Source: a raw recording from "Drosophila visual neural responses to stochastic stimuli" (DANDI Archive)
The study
The authors altered ion channel expression in single cell types of the living fruit fly's motion-detection circuit. Direction-selective T4 (light edges) and T5 (dark edges) cells compare signals from neighbouring points in space; T4 receives excitation from Mi1 and Tm3 and inhibition from Mi4 and CT1.

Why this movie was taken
It is one of many recordings from manipulated and control flies, not chosen for its content, and may be uneventful. This female overexpresses the potassium channel slowpoke in Mi1. Two-photon imaging (930 nm) of T4 and T5 in the optic lobe; GCaMP6f brightens as calcium rises. Left: fluorescence, fixed contrast. Right: dF/F against each pixel's 25th percentile, black -35.7% to white +240.6%, dim pixels damped. 195 frames, 0 to 59.69 s, about 0.31 s apart (4 raw frames averaged; 13 Hz assumed, although a header says 3 Hz). This is only the start of the session (raw frames 1-780 of 12762). The stimulus shown is not stored; stripes or uniform flicker are probably stray stimulus light. Apparently already motion-corrected: black margins and jumps possible; 9 raw frames were moved back. Scale not recorded; the view may be rotated or mirrored. No structure is labelled.

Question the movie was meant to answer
Does T4/T5 calcium change during the clip, and if so where, when and for how long?

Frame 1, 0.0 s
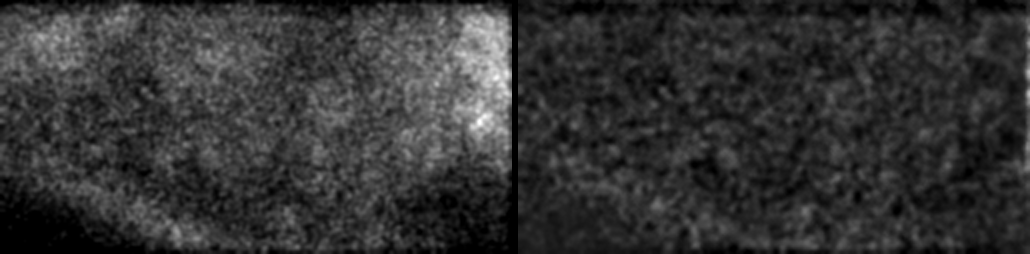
T4 and T5 neurons, the fly's first direction-selective cells, are at or near resting calcium as the clip opens. In the dF/F view the tissue shows only fine mottling around baseline, with no cluster of neurites standing out, in the close-up either; this grain is mostly photon noise.

From other work, T4 dendrites lie in the medulla and T5 dendrites in the lobula, and both send axons to four direction-tuned layers of the lobula plate. Each T4 cell combines excitation from Mi1 and Tm3 with spatially offset inhibition from Mi4 and CT1, so a light edge moving one way depolarizes it, calcium enters, and GCaMP6f brightens. T5 does the equivalent for dark edges. Here the raw fluorescence is a diffuse neuropil-like mass, brightest at one end and bounded by dark, unlabelled tissue. That brightness probably reflects dense processes or more indicator rather than activity, and I cannot assign layers or separate T4 from T5.

Slowpoke is a calcium-activated potassium channel. Extra channels in Mi1 should hasten its repolarization, probably making its drive to T4 smaller or briefer, while T5, which lacks Mi1 input, should be less affected. The clip can show whether calcium rises, but not, without a control, what slowpoke changed.

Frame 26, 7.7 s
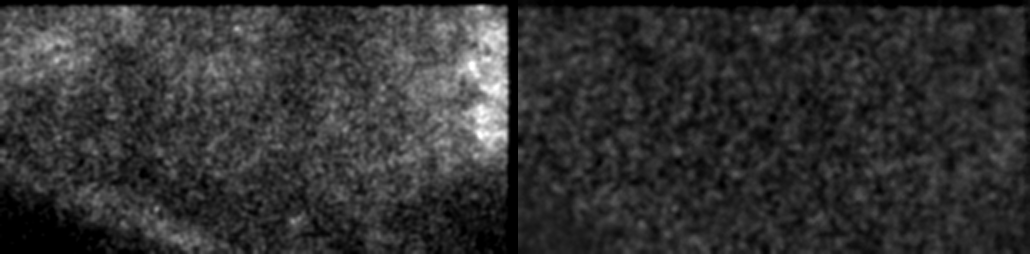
T4 and/or T5 neurons show a broad, weak calcium rise just after the clip opens, then return to near rest until 7.7 s. From 0.3 to 0.9 s the neuropil away from its bright end is about 20-30% brighter in raw fluorescence than over the following seconds, and it has largely settled by 1.5-1.8 s. The bright end does not share the rise, which argues against a change of laser power or a wash of stray light; a slight focal settling could still add to it. Recordings from other flies also brighten in their second frame, so something at the start of the session, such as the stimulus screen or the scanning laser coming on, probably drives many cells together for a moment.

After that no group of neurites rises above the dF/F mottling and holds there. The strong strips at the image border come from motion correction moving tissue in and out of view, so they are not calcium entry. The quiet probably means that no effective moving edge has reached these cells yet. It cannot be credited to extra slowpoke in Mi1: T5, which lacks Mi1 input, may be just as quiet, and the stimulus is unknown.

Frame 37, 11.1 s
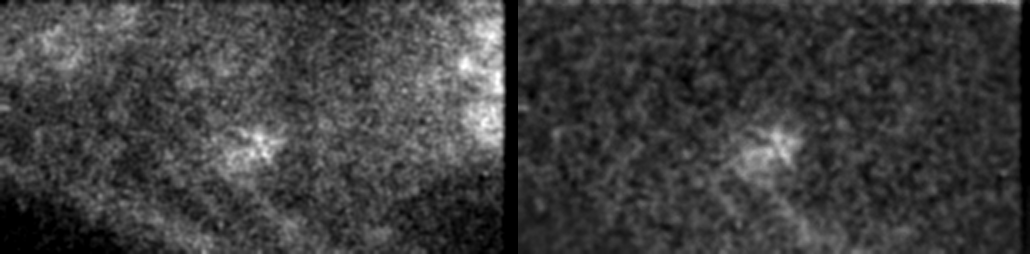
A small group of T4 and/or T5 neurites has raised its calcium, the first clear local response of the clip. Calcium was still flat here at 10.5 s; at 10.8 s a weak patch and a thin process appear nearer the margin, and by 11.1 s a compact, branched patch deeper in the middle of the neuropil stands out in both fluorescence and dF/F, with dF/F near +140%. Most of the rise therefore took about 0.3 s. Thin processes run from the patch toward the nearby unlabelled tissue and are raised more weakly. Most of the surrounding neuropil stays near baseline, which argues against a global brightness change; the branched form looks like arbors with their connecting neurites, though a focal shift could add a little.

T4 and T5 are retinotopic, so an edge crossing a small part of the visual field could depolarize just a few neighbouring cells and open their voltage-gated calcium channels. The shift of the brightest spot between these two frames already hints at movement through the array, although spontaneous activity is also possible. If these are T4 cells, Mi1 with extra slowpoke has not abolished their responses, but T5 could equally be responsible.

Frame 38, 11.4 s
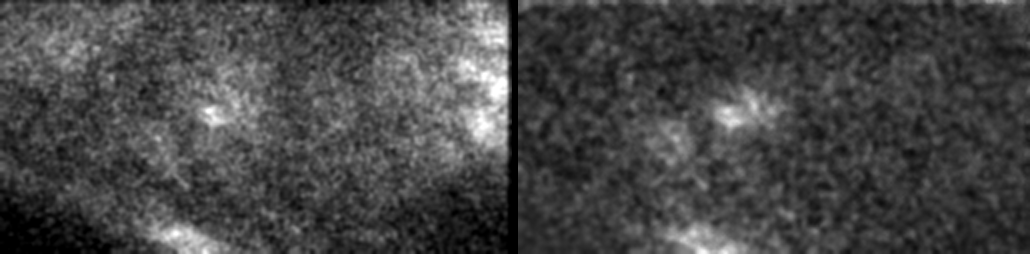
The calcium response has moved on to other T4 and/or T5 neurites instead of building up in the first group. The branched patch from 11.1 s and its thin processes have largely dropped back toward baseline. A compact cluster beside it is now bright, a weaker one lies further along in the same direction, and a strong one has appeared at the neuropil's margin, near the unlabelled tissue. The bright end of the neuropil has barely shifted, so tissue movement does not readily explain the displacement. The marginal cluster touches the image border, but it is compact and bright in raw fluorescence too, so it is probably real.

Sequential recruitment of neighbours is what a retinotopic array should do as an edge sweeps across the visual field, which makes isolated spontaneous firing less likely. The separate clusters could be arbors of the same columns at different levels, or different cells. The first patch's loss within about 0.3 s suggests a brief calcium pulse, near the limit of GCaMP6f's decay.

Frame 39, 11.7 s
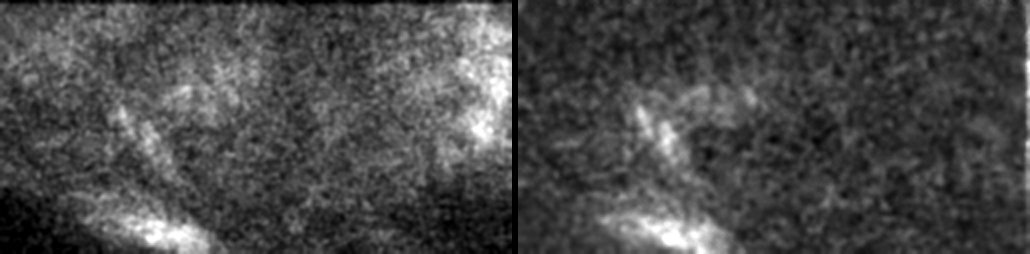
T4 and/or T5 activity keeps travelling the same way through the neuropil. The compact cluster that was bright at 11.4 s has faded to a weak arc, while the faint patch ahead of it has become two bright, roughly parallel streaks. Their elongated form, and a fainter trail running from them toward the neuropil's margin, suggest calcium in narrow neurites as well as arbors.

The marginal cluster behaves differently: it stays bright and spreads along the margin in the same direction, perhaps because new neurites join before the first have recovered. Two separate zones advancing together strengthen the idea that neighbouring retinotopic columns are being recruited by one moving edge, probably seen in different layers or compartments, or in T4 and T5 separately. The bright far end of the neuropil remains at baseline, so the response is still local. A small tissue shift may expose slightly more of the marginal cluster, but it cannot explain the new streaks.

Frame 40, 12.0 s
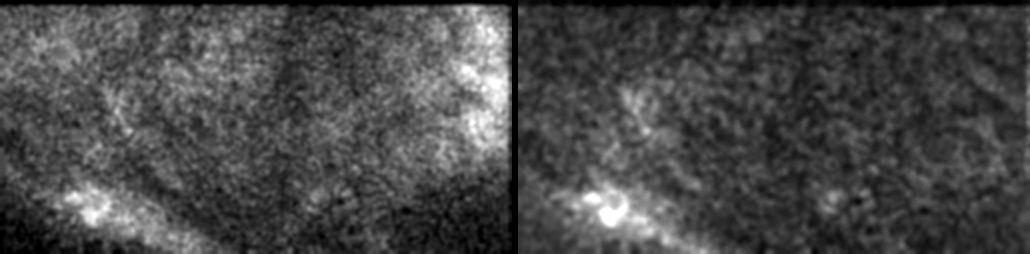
The two active zones of T4 and/or T5 neurites now part ways: the inner one is dying out while the marginal one moves on and strengthens. The parallel streaks of 11.7 s have dropped to a faint forked process with a bead on it, so most calcium there cleared within one frame, as in the earlier groups. Along the margin, the peak has advanced in the same direction into a compact spot and a horseshoe-shaped profile near the top of the dF/F scale, leaving a weaker trail that probably reflects calcium still clearing from neurites active earlier.

The horseshoe could be arbors curving around an unlabelled profile, or a cell body, since GCaMP6f is largely kept out of the nucleus; I cannot tell which. The tissue has shifted slightly, exposing more of the margin, but that does not explain the advance along it. The inner decline may mean the edge has left those cells' receptive fields, or that their next neighbours are out of focus.

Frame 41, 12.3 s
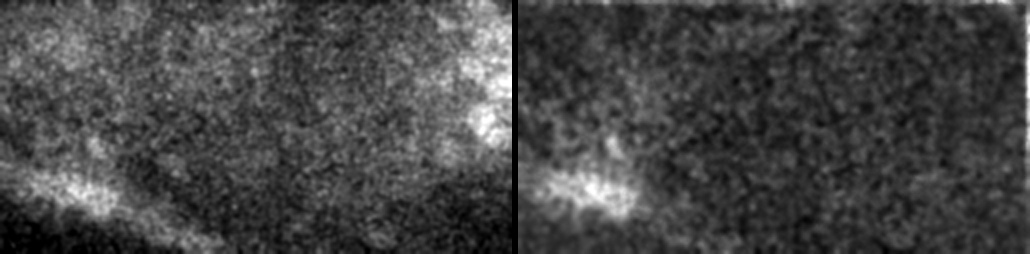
T4 and/or T5 activity along the neuropil margin has passed its peak and is spreading ahead. The horseshoe of 12.0 s has dimmed to a faint ring, while the spot just ahead of it keeps the brightest calcium. A broad, weaker signal now extends further along the margin in the direction of travel, and the trail behind has largely gone. Recruitment of new neurites in front while those behind clear is what a moving edge should produce, though their lower dF/F may mean weaker drive or fewer responding cells in the focal plane.

The inner zone is not quite finished, as I suggested earlier: the forked process and its bead have faded, but a short streak further along and closer to the margin, barely visible before, has brightened. It could be a late-recruited arbor or a neurite running toward the marginal zone. The tissue shifted again, so small displacements are unreliable and some dimming may be focal, but the shift does not readily explain the forward spread.

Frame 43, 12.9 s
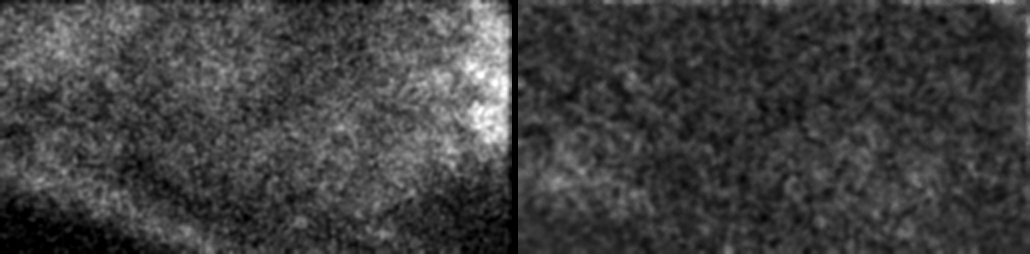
The T4 and/or T5 response is ending: calcium in the marginal neurites has nearly returned to baseline and no new group has lit up ahead of them. Most of the fall came in the first 0.3 s, leaving a dim band along the margin at 12.6 s. By 12.9 s only a faint patch remains at its leading end, which fits the last-recruited neurites clearing last. The short inner streak was already almost gone at 12.6 s. From first rise to near-baseline, the whole episode lasted roughly 2 s, although each group was bright for much less.

So steep a drop suggests that calcium entry stopped across the zone, with pumps and buffers then clearing the rest. The edge has probably left these receptive fields, or its path now lies beyond the imaged tissue. A slight focal shift may exaggerate the dimming. The broad, faint lift across the neuropil toward its bright end is too near the noise, and too likely to reflect tissue shift, to call a response.

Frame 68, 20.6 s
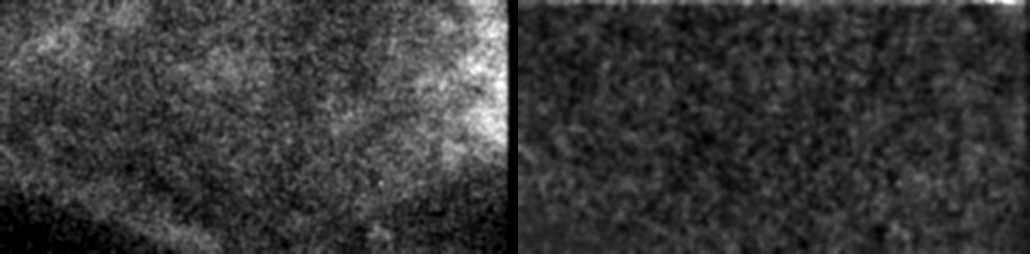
T4 and/or T5 neurites near the bright end probably raise their calcium twice in this interval, but the stepwise travelling activity does not return. After the first episode the remaining faint patches fade by about 14.2 s, and the neuropil is quiet until 16.6 s. At 16.9 s a strip between the bright end and the unlabelled tissue brightens sharply in both fluorescence and dF/F, to about +120%, with a fainter lift in the middle; by 17.2 s it has mostly gone, while a small weak patch lingers at the opposite margin until 17.5 s. The same strip rises again, more weakly, at 19.1-19.4 s, together with a small spot nearer the middle, and is at baseline by 20.6 s.

The tissue moves little sideways at 16.9 s, and the strip far exceeds its quiet range, so a brief calcium response is likely. A focal shift that brings denser processes into view is still possible, because a small profile beside the unlabelled tissue brightens with it. Most other flies' recordings show no response at 16.9 s, which makes a shared stimulus a less likely cause and spontaneous activity more likely. How extra slowpoke in Mi1 affects any of this remains untestable here.

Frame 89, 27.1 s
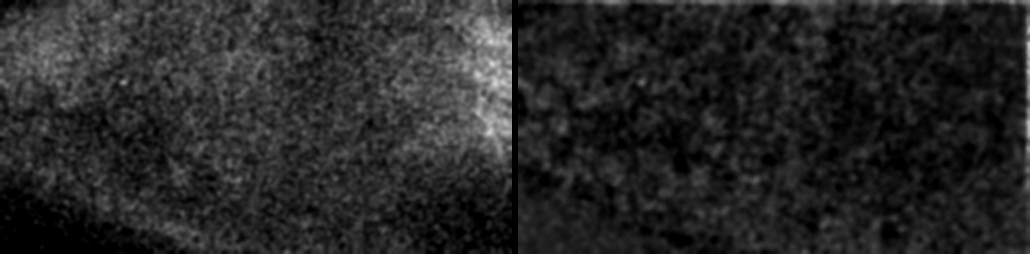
T4 and/or T5 neurites fire a second travelling response, weaker than the first, and it again moves away from the neuropil's bright end. At 22.2 s the strip beside the unlabelled tissue near the bright end rises, then at 22.8 s a compact, irregular patch between the middle of the neuropil and its margin. At 23.1 s a cluster in the middle takes over, at 23.4 s patches farther along, and at 23.7 s a broad, patchy area deeper in the neuropil; by 24.3 s calcium is back near baseline. The peaks reach roughly +80-100%, less than half of those at 12 s. The brain jitters sideways in some of these frames, but far less than the distance the activity covers, so shift does not explain the steps.

This order is what a moving edge should produce in a retinotopic array. Recordings from other flies also respond around 22.5-24.5 s, so a shared visual stimulus is probably driving it. The weaker calcium could mean a less preferred direction, a different edge polarity or fewer cells in focus; reduced drive from Mi1 cannot be singled out. By 27.1 s most of the tissue, including the bright end, looks dimmer and blurred, which suggests movement out of focus, not inhibition lowering calcium.

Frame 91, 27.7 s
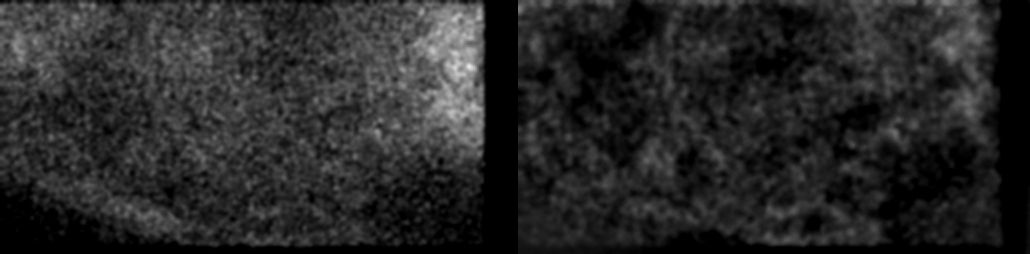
T4 and T5 show no convincing calcium response here; what changed is the position of the brain. By 27.4 s the neuropil's bright end has moved inward and a black margin has opened beside it, and at 27.7 s it lies differently again. The dF/F lift at that end follows the displaced tissue: densely labelled neurites now sit over pixels whose baseline was set by dimmer tissue, so they look active without any calcium entering. The neuropil margin is blurred at 27.4 s and crisper at 27.7 s, so the focal plane probably shifted too. This supports my reading of the dimming at 27.1 s as movement out of focus.

The fly probably moved, since leg or proboscis movements and muscle contractions in the head commonly displace the brain in such preparations. The small bright spot near the bright end and the faint curved band along the margin at 27.7 s could be weakly active neurites, but they appear only as the tissue jumps. A real but small T4 or T5 response could be hidden in these frames.

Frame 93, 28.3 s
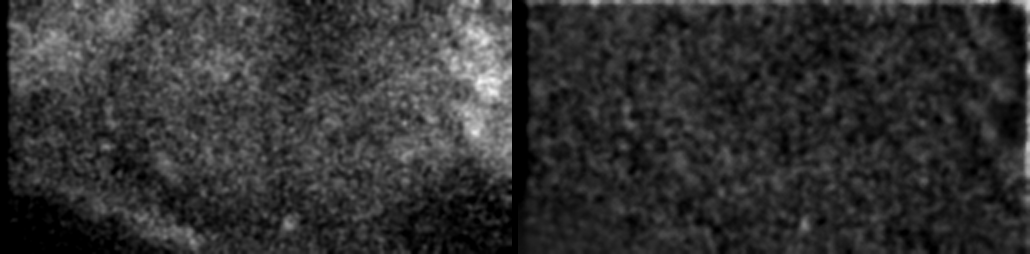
T4 and T5 remain near resting calcium, while the brain settles back into view after its jump. At 28.0 s the neuropil is still blurred and its bright end has a faint doubled edge, as if the tissue moved while that frame was being collected. By 28.3 s the bright end has swung back and shows distinct spots and clumps again, yet its dF/F is flat or slightly below baseline. Refocused dense neurites therefore explain these spots better than calcium entry.

The dF/F lifts at 27.7 s, including the small spot near the bright end and the curved marginal band, do not survive the return, so they were probably movement effects. The broad, weak lift at 28.0 s disappears with them.

One compact profile near the neuropil margin stands out at 28.3 s in fluorescence and weakly in dF/F. It may be the resting structure noted earlier, now in sharper focus, although a small calcium rise in a single neurite or cell body remains possible.

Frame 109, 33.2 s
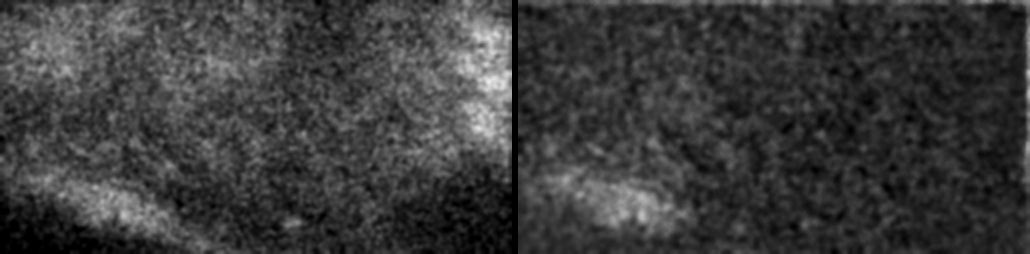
T4 and/or T5 neurites along the neuropil margin raise their calcium in a new strong response, starting at the end away from the brightest tissue. The population is near rest through 32.6 s. At 32.9 s a faint lift appears at the far end of the margin, and by 33.2 s a wide band stands out in both fluorescence and dF/F, to about +130%, with a weaker, uncertain lift in the neuropil beside it. Most of the rise therefore took about 0.3 s. The same strip was already visible at rest in nearly this position, and the bright end stays flat in dF/F, so sideways movement is a poor explanation; a local focal change could still add to it.

Between these two frames the brightest part has already shifted along the margin toward the bright end, so neighbouring neurites are probably being recruited in turn, as by a moving edge. The band is broader than the compact clusters at 11-12 s, perhaps because many columns are crossed at nearly the same time.

The compact profile from 28.3 s recurs while the cells are otherwise quiet, moving with the tissue, which supports a resting structure.

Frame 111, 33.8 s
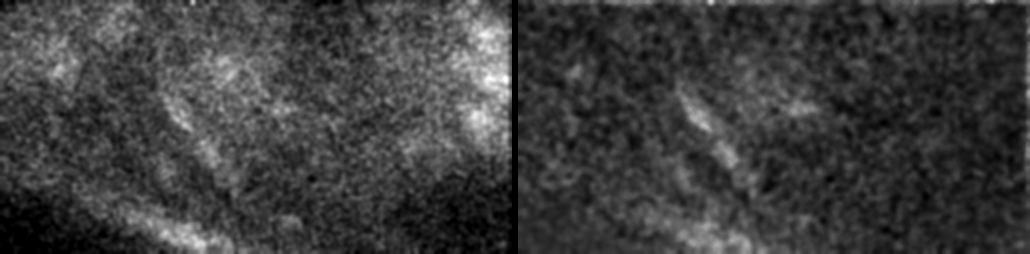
T4 and/or T5 activity now travels in two zones, much as it did at 11-12 s. Along the neuropil margin, the calcium peak advances toward the bright end while its starting stretch falls back, sharpening into a brighter, more compact group at 33.5 s before moving on and weakening. The compact resting profile nearby barely moves, so tissue shift does not explain the advance, and sequential recruitment by a moving edge fits well.

Deeper in the neuropil, a narrow oblique streak, flat at 33.2 s, lights up within 0.3 s. By 33.8 s it has dimmed into two segments reaching closer to the margin, while a weaker patch rises beside it, toward the bright end. The streak probably marks one or a few neurites linking arbors at different depths, and its segments could be uneven clearance, a newly active neighbour or a focal change. T4 and T5 remain indistinguishable.

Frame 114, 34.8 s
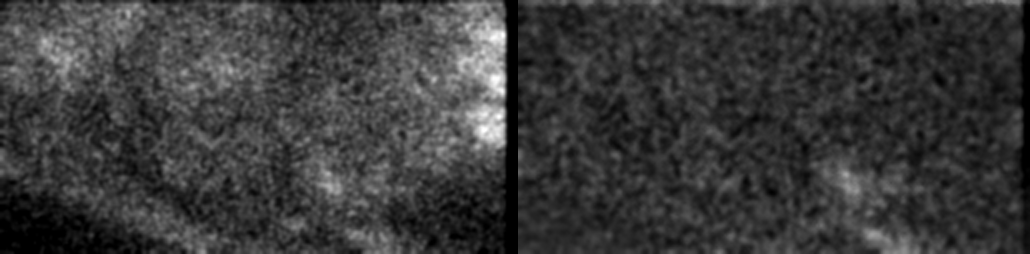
T4 and/or T5 activity keeps stepping through the neuropil, each group of neurites firing briefly as the next takes over. The weak patch beside the streak at 33.8 s was the start of the next response: by 34.2 s it is a bright, branched cluster, while the streak fades to its end nearest the margin. At 34.5 s that cluster has nearly cleared and a compact, forked one is bright closer to the margin, toward the bright end. By 34.8 s this too has dimmed, and another has appeared beyond it, at the edge of the view. The resting profile hardly moves, so tissue shift cannot explain these steps.

This strengthens the case for a moving edge recruiting retinotopic neighbours. The original marginal response weakens to a diffuse lift and is largely gone by 34.8 s. The newest cluster could be its continuation, with part of its path outside the view, or the inner wave reaching the margin; I cannot tell which.

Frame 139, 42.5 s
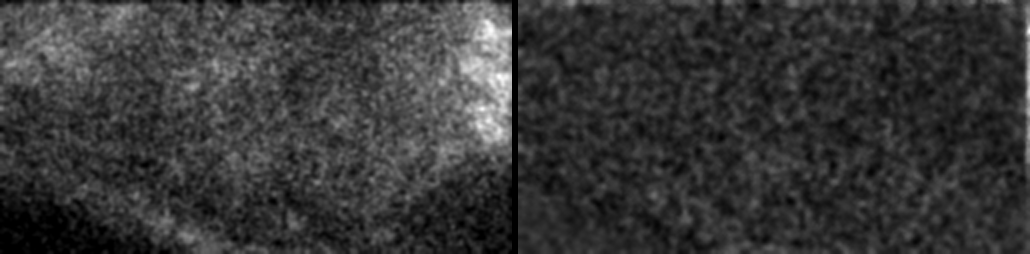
T4 and T5 calcium returns to near rest after the travelling response, and only small or diffuse rises follow. The last clusters from 34.8 s fade through a weak ring at 35.1-35.4 s and are at baseline by 36.0 s, so the cells cleared their calcium within about 1.2 s. A compact patch near the margin flickers up at 36.3 s, close to where that wave ended. Weak lifts follow at 38.2 s, in the strip beside the unlabelled tissue near the bright end, and at 39.1 s, in a small patch deeper in the neuropil.

The clearest is at 40.0 s, when the same strip brightens broadly to nearly +90%. At 40.3 s it is weaker and a faint patch shows in the middle; by 40.6 s only that patch remains, and by 41.2 s the cells are quiet. This could be a weak response passing away from the bright end, or several arbors firing separately. The tissue hardly moves sideways, but a focal change beside the bright end remains possible. Most other flies' recordings are quiet at these moments, so a shared stimulus is less likely than spontaneous firing.

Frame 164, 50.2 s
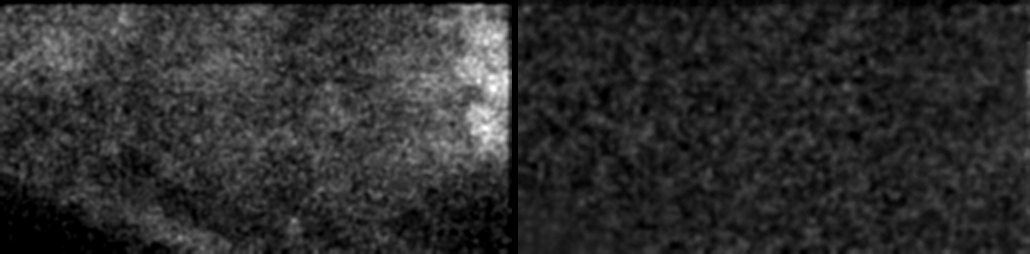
T4 and/or T5 neurites fire a weak travelling response that moves toward the neuropil's bright end, as the strong one at 33-35 s did. The cells show only faint, uncertain lifts through 45.2 s. At 45.5-45.8 s an irregular patch rises deep in the neuropil, far from the bright end. At 46.2 s two patches light up in the middle, and at 46.5 s the activity peaks near +100% in a broad area and a compact group close to the bright end. At 46.8 s only a diffuse lift remains, near the margin by the bright end, with a small remnant at 47.1 s, and calcium is at baseline by 47.4 s. The tissue stays within its usual small jitter, so sideways shift is a poor explanation for the steps.

Sequential recruitment again fits an edge crossing a retinotopic array, and recordings from most other flies also respond at about 45-47 s. Calcium rises less than in the strong episodes, perhaps because this edge suits fewer of the cells in focus.

At 48.9-49.2 s a compact, oblique patch reappears where the last remnant lay, then clears by 49.5 s; it could be a late or spontaneous response in a few columns.

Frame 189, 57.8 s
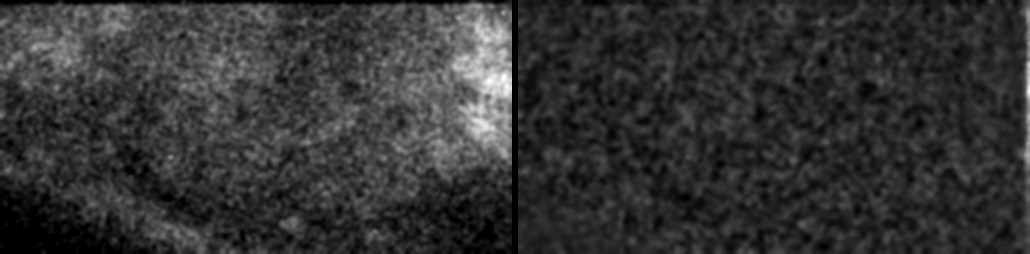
T4 and T5 stay near resting calcium through this interval, with at most tiny responses in one part of the neuropil. Between its middle and its margin a small irregular patch is slightly raised at 53.5 s, a short oblique streak lies near the same place at 54.2 s, and a small patch returns there at 56.6 s, gone by 57.8 s. All are far weaker than the travelling responses and barely clear the noise. They could be one or a few neurites firing briefly, or a fine resting process moving through focus. Sideways position is nearly the same when the spot is present and when it is absent, so focus is the likelier non-calcium cause.

No neighbours are visibly recruited, so nothing here points to a moving edge. The clumps at the bright end only shift and refocus, with flat dF/F away from the border. The resting profile near the margin sharpens at 55.4 s, probably also through focus. The cells' low baseline between episodes thus persists, but slowpoke's contribution remains untestable.

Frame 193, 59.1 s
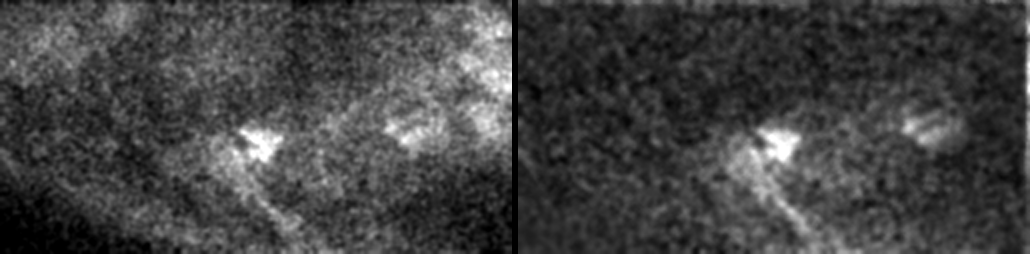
T4 and/or T5 neurites begin a third strong episode just before the clip ends. The cells are quiet through 58.2 s, and a lift near the margin at 58.5 s barely clears the noise. By 58.8 s a compact group near the bright end has raised its calcium, with a broad, weak rise in the neuropil between the middle and the margin. Within another 0.3 s a branched cluster in the middle goes from baseline to the top of the dF/F scale, and a thin process beside it, running toward the margin, becomes visible. This is probably an arbor group with a connecting neurite. The bright end stays nearly in place, so tissue shift is a poor explanation.

The group near the bright end stays active and spreads slightly, while the strongest new activity appears farther from that end. This may be an edge moving opposite to the one at 33-35 s, or two separately driven sites; two frames cannot decide. The strong response also shows that the preceding quiet was not lost responsiveness.

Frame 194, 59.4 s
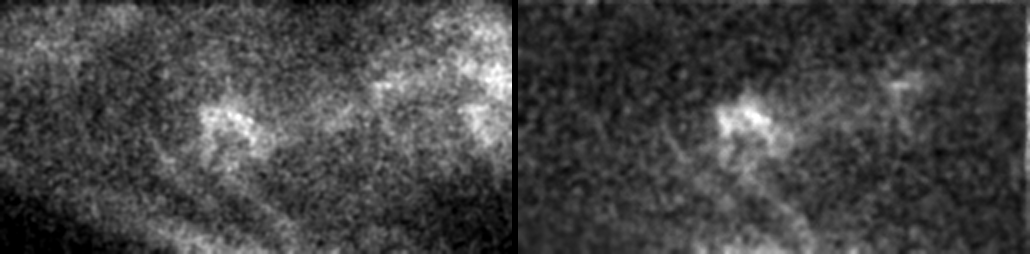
T4 and/or T5 activity is now travelling, and it moves away from the neuropil's bright end. The branched cluster that peaked at 59.1 s has largely cleared within 0.3 s, and an arched, patchy group is now bright just beyond it, farther from that end and deeper from the margin. Its weaker arm reaches back toward the old site, perhaps calcium still clearing. The group near the bright end also fades as a smaller, weaker one appears beside it, displaced in a similar direction.

The thin process toward the margin dims without moving, and the bright end holds its position, so tissue shift does not readily explain these steps. They favour an edge recruiting retinotopic neighbours, roughly opposite to the one at 33-35 s, over two static sites. If so, a different direction-tuned subset may be responding, but I cannot identify subtypes.

A wide, moderate lift along the margin may be another active zone, though it touches the image border and remains uncertain.

